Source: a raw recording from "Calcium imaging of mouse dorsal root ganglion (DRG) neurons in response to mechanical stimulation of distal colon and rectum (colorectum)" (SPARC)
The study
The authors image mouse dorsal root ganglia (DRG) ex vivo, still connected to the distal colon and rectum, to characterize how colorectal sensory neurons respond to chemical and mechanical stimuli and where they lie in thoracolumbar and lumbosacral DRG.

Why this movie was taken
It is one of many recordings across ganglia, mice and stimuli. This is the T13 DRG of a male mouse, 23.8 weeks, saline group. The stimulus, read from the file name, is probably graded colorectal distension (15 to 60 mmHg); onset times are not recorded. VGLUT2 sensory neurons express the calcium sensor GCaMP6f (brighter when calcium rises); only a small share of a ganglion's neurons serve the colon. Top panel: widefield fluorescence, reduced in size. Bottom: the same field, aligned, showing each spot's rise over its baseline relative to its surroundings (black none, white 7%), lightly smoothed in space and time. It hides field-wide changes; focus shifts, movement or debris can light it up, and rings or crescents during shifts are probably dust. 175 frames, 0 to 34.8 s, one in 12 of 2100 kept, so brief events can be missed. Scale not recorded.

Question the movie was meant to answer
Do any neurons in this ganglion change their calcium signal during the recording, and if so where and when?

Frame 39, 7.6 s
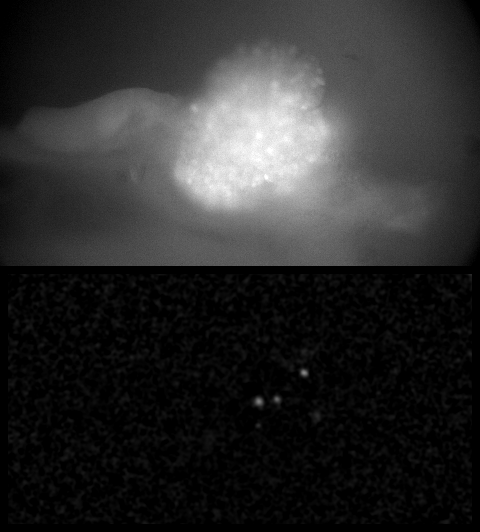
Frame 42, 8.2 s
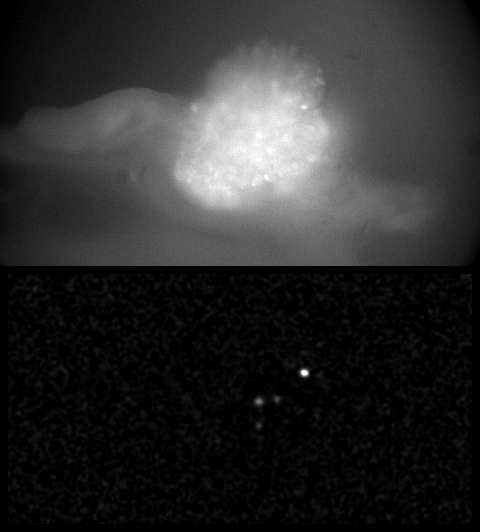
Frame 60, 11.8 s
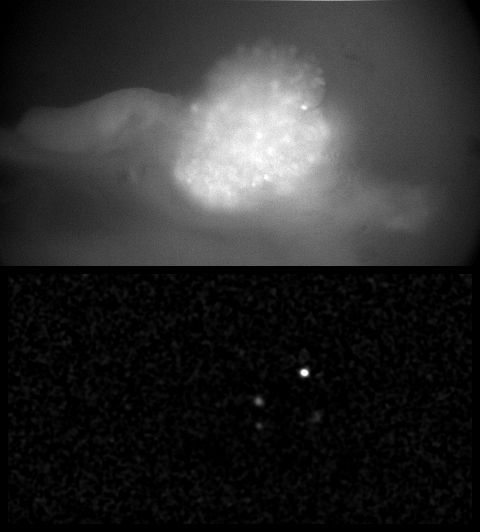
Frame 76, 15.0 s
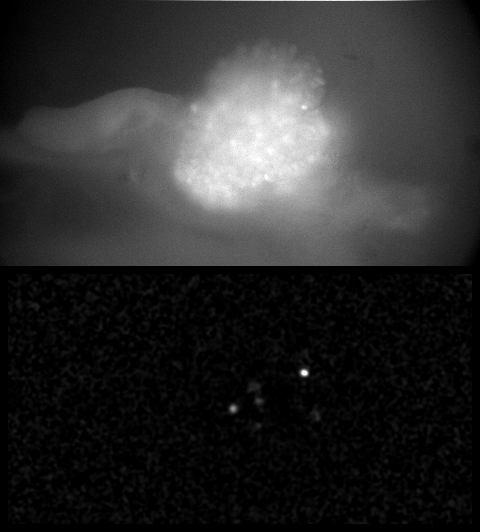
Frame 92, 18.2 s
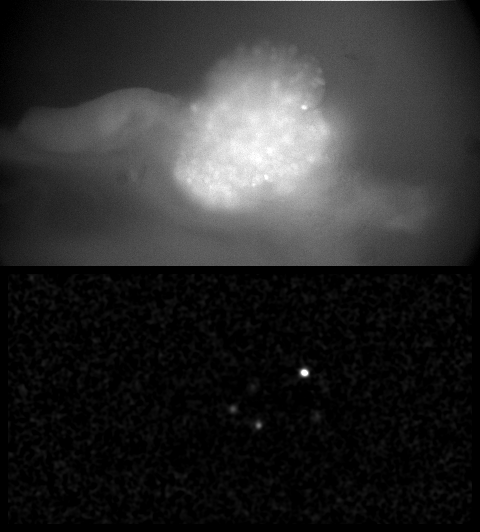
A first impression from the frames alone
Possible shared slow rhythm of about 8 to 9 s, with two groups of neurons out of phase. The notes treat these cells as firing independently, but their onsets line up. Seen: the fourth neuron rises from about 7, 15.5 and 24 s, with a faint return near 33.5 s. The third neuron starts near 7 s, reloads after its dip near 16 s, shows a weak transient near 24.5 s and starts its second train at 25.6 s. The far-side soma rises from about 12.3, 20.4 and 29 s, between those times. Each cell's intervals are about 8 to 9 s, although the third neuron's extra burst near 31 s does not fit. Known: colonic muscle contracts rhythmically and can excite mechanosensitive afferents. Inference: one slow peripheral cycle could drive two groups at different phases, for example from different gut sites or layers. Only about three cycles exist, and the pattern was noticed after the fact, so chance is a serious alternative.

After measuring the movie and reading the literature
Bursting nerve cells, no proven shared 8-second rhythm
Seven nerve cells in this mouse ganglion switch on and off, and two of them rise and fall together more than chance predicts, but an 8-to-9-second beat seen in three of them depends on which cells and bursts are counted and did not repeat in four other recordings of the same ganglion.

Two things come first. The test that decides the claim, a shared rhythm after allowing for the choice of cells and onsets, did not support it; and pressure recording, muscle relaxant and full-rate frames were not available.

The activity itself is real. All seven of seven cell-sized spots examined in this T13 ganglion brighten and fade in the raw fluorescence relative to their surroundings, by 2.7 to 20%, with tissue movement of about 0.1 pixel or less. Signals often hold for seconds, as expected when GCaMP6f transients sum (PMC6513768).

The claim concerns three of these seven: the edge and small cells together, the far-side cell in between, every 8-9 s. The listed rises exist, but so do others: the far-side cell at 2.0 s, the small cell at 4.0, 8.8 and 25.6 s, the edge cell at 31.0 s. Evidence for the rhythm is the hand-picked list, which beats chance even after choosing the best three of seven cells (p 0.00-0.03), all measured rises of the three named cells (p 0.026) and their mean autocorrelation (p 0.008). But the list was compiled by noticing the pattern. With automatic rises, the best triple gives p 0.15-0.32 and all cells 0.22-0.41; autocorrelation gives 0.10 and 0.19. In simulations with three rhythmic cells among seven, these corrected tests found 35-40 of 40 cases at 0.3 s jitter, 28-37 at 0.8 s, and only 11-16 at 1.5 s. So a regular rhythm is unlikely; a loose one is not excluded. None of four other recordings of the ganglion shows it.

The grouping fares better. The edge and small cells share a slow time course (r 0.81), higher than any of 663 pairs taken across different movies; the far-side and dim cells may too (r 0.73, 2 of 663). At the level of individual rises neither pair is significant after correction, and antiphase has only p 0.034 uncorrected for the edge cell and 0.33 for the small cell.

The best reading is irregular trains, with one or two of 21 pairs sharing a slow envelope, and no demonstrated clock. The cause is untested. The programmed 5-s pressure steps could set a common response window, although a 5-s period is not significant; gut contraction is possible in principle (PMC6288476) but unrecorded. Colonic origin, and evoked or ongoing firing, cannot be told.

The parts of the source paper I read do not report this. The 35-s excerpt, not image processing, is the likeliest reason that chance spacing looks rhythmic. A longer recording with colonic pressure would settle it.

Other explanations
1. Timing set by the distension programme, 5-s steps, about 20%. For: could give C3 and C4 one response window; several large rises (C2 1.6, C3 7.6, C5 12.6, C3 16.4, C2 21.8, C3 26.2, 31.0 s) are near 5 s apart. Against: R at 5.0 s 0.34, p 0.14, searched over periods p 0.89; C1 is bright at t=0; under about 0.1 px movement although the paper reports over 30 um (this file's scale is unknown). Step times are unrecorded.
2. Fully independent cells, covariation by chance or slow drift, about 12%. For: rises of no pair survive correction. Against: C3-C4 exceeds all 663 cross-movie pairs, with the caution that these pairs reuse 41 cells.
3. Rhythmic gut contraction driving two groups, about 6%. For: muscular afferents can respond to contraction (PMC6288476); the recording Krebs lists no relaxant; uncorrected tests above. Against: corrected tests, no repeat. The colon pacemaker paper opened gives about 15 per min, 4 s; R at 4.3 s 0.15, p 0.65. Other gut rhythms were not tested.
4. Artefact, about 2%. The raw top panel was measured, not the smoothed, clipped bottom panel. Keeping 1 frame in 12 could hide brief events or alias fast field-wide flicker, but not make local, separate, seconds-long rises. Size reduction may blend neighbours; C3 and C4 are about 70 px apart and C5 and C6 about 30 px, beyond their rings. Brightness steps at 25.6 and 30.6 s are 0.5-0.9 grey levels, the second coinciding with C3's last burst. Clipping flattens C2 and C4. Excerpting to 35 s does limit the record to 3-4 cycles, which can make chance spacing look rhythmic.

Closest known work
Nearest: PMC6513768 (opened by keyword), same lab, GCaMP6f in colorectal DRG neurons, 5-s distension steps, transients summing above 0.5 Hz. Same kind of signal; no slow rhythm or phase groups in the passages read. What is left as new: nothing established; only the unexplained C3-C4 covariation in one movie.
PMC3791392 (opened by keyword): ongoing calcium transients in spinal afferent endings in stretched mouse colon, with nifedipine and hexamethonium; endings, not somata.
PMC11017743 (opened by keyword): spontaneous DRG activity in inflammatory pain models, in vivo.
PMC12140901 (opened by keyword): clustered DRG firing after nerve injury, linked to vessel movement and not seen in uninjured DRG; the mouse here is from the saline group.
PMC6288476 (opened by keyword): review, muscular afferents activated by contraction.
PMC7806270 (opened by keyword): colon pacemaker cells near 15 per min.
Eight searches showed no title or opening on antiphase DRG groups at 8-9 s; a limited search.

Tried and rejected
My first draft said the C3-C4 covariation did not survive correction. That was a limit of the test (145 shifts, 21 pairs); with 4000 surrogates and 663 cross-movie pairs it does survive for slow traces, not for rises, so the claim of independent firing was withdrawn.
The three-cell autocorrelation (p 0.008) was rejected as evidence after correcting for choice of cells (p 0.10). The reader's list (p 0.00-0.03 after choice of cells) was not accepted because its onsets were chosen after seeing the pattern.
Stimulus timing from tissue movement: none usable in the five T13 movies; the L1 movie shifted up to 0.7 px. Timing from brightness: steps at 25.6 and 30.6 s, unexplained. A bright line in row 0 is probably a camera or export artefact: the dust stays put. A 5-s rhythm: not significant.

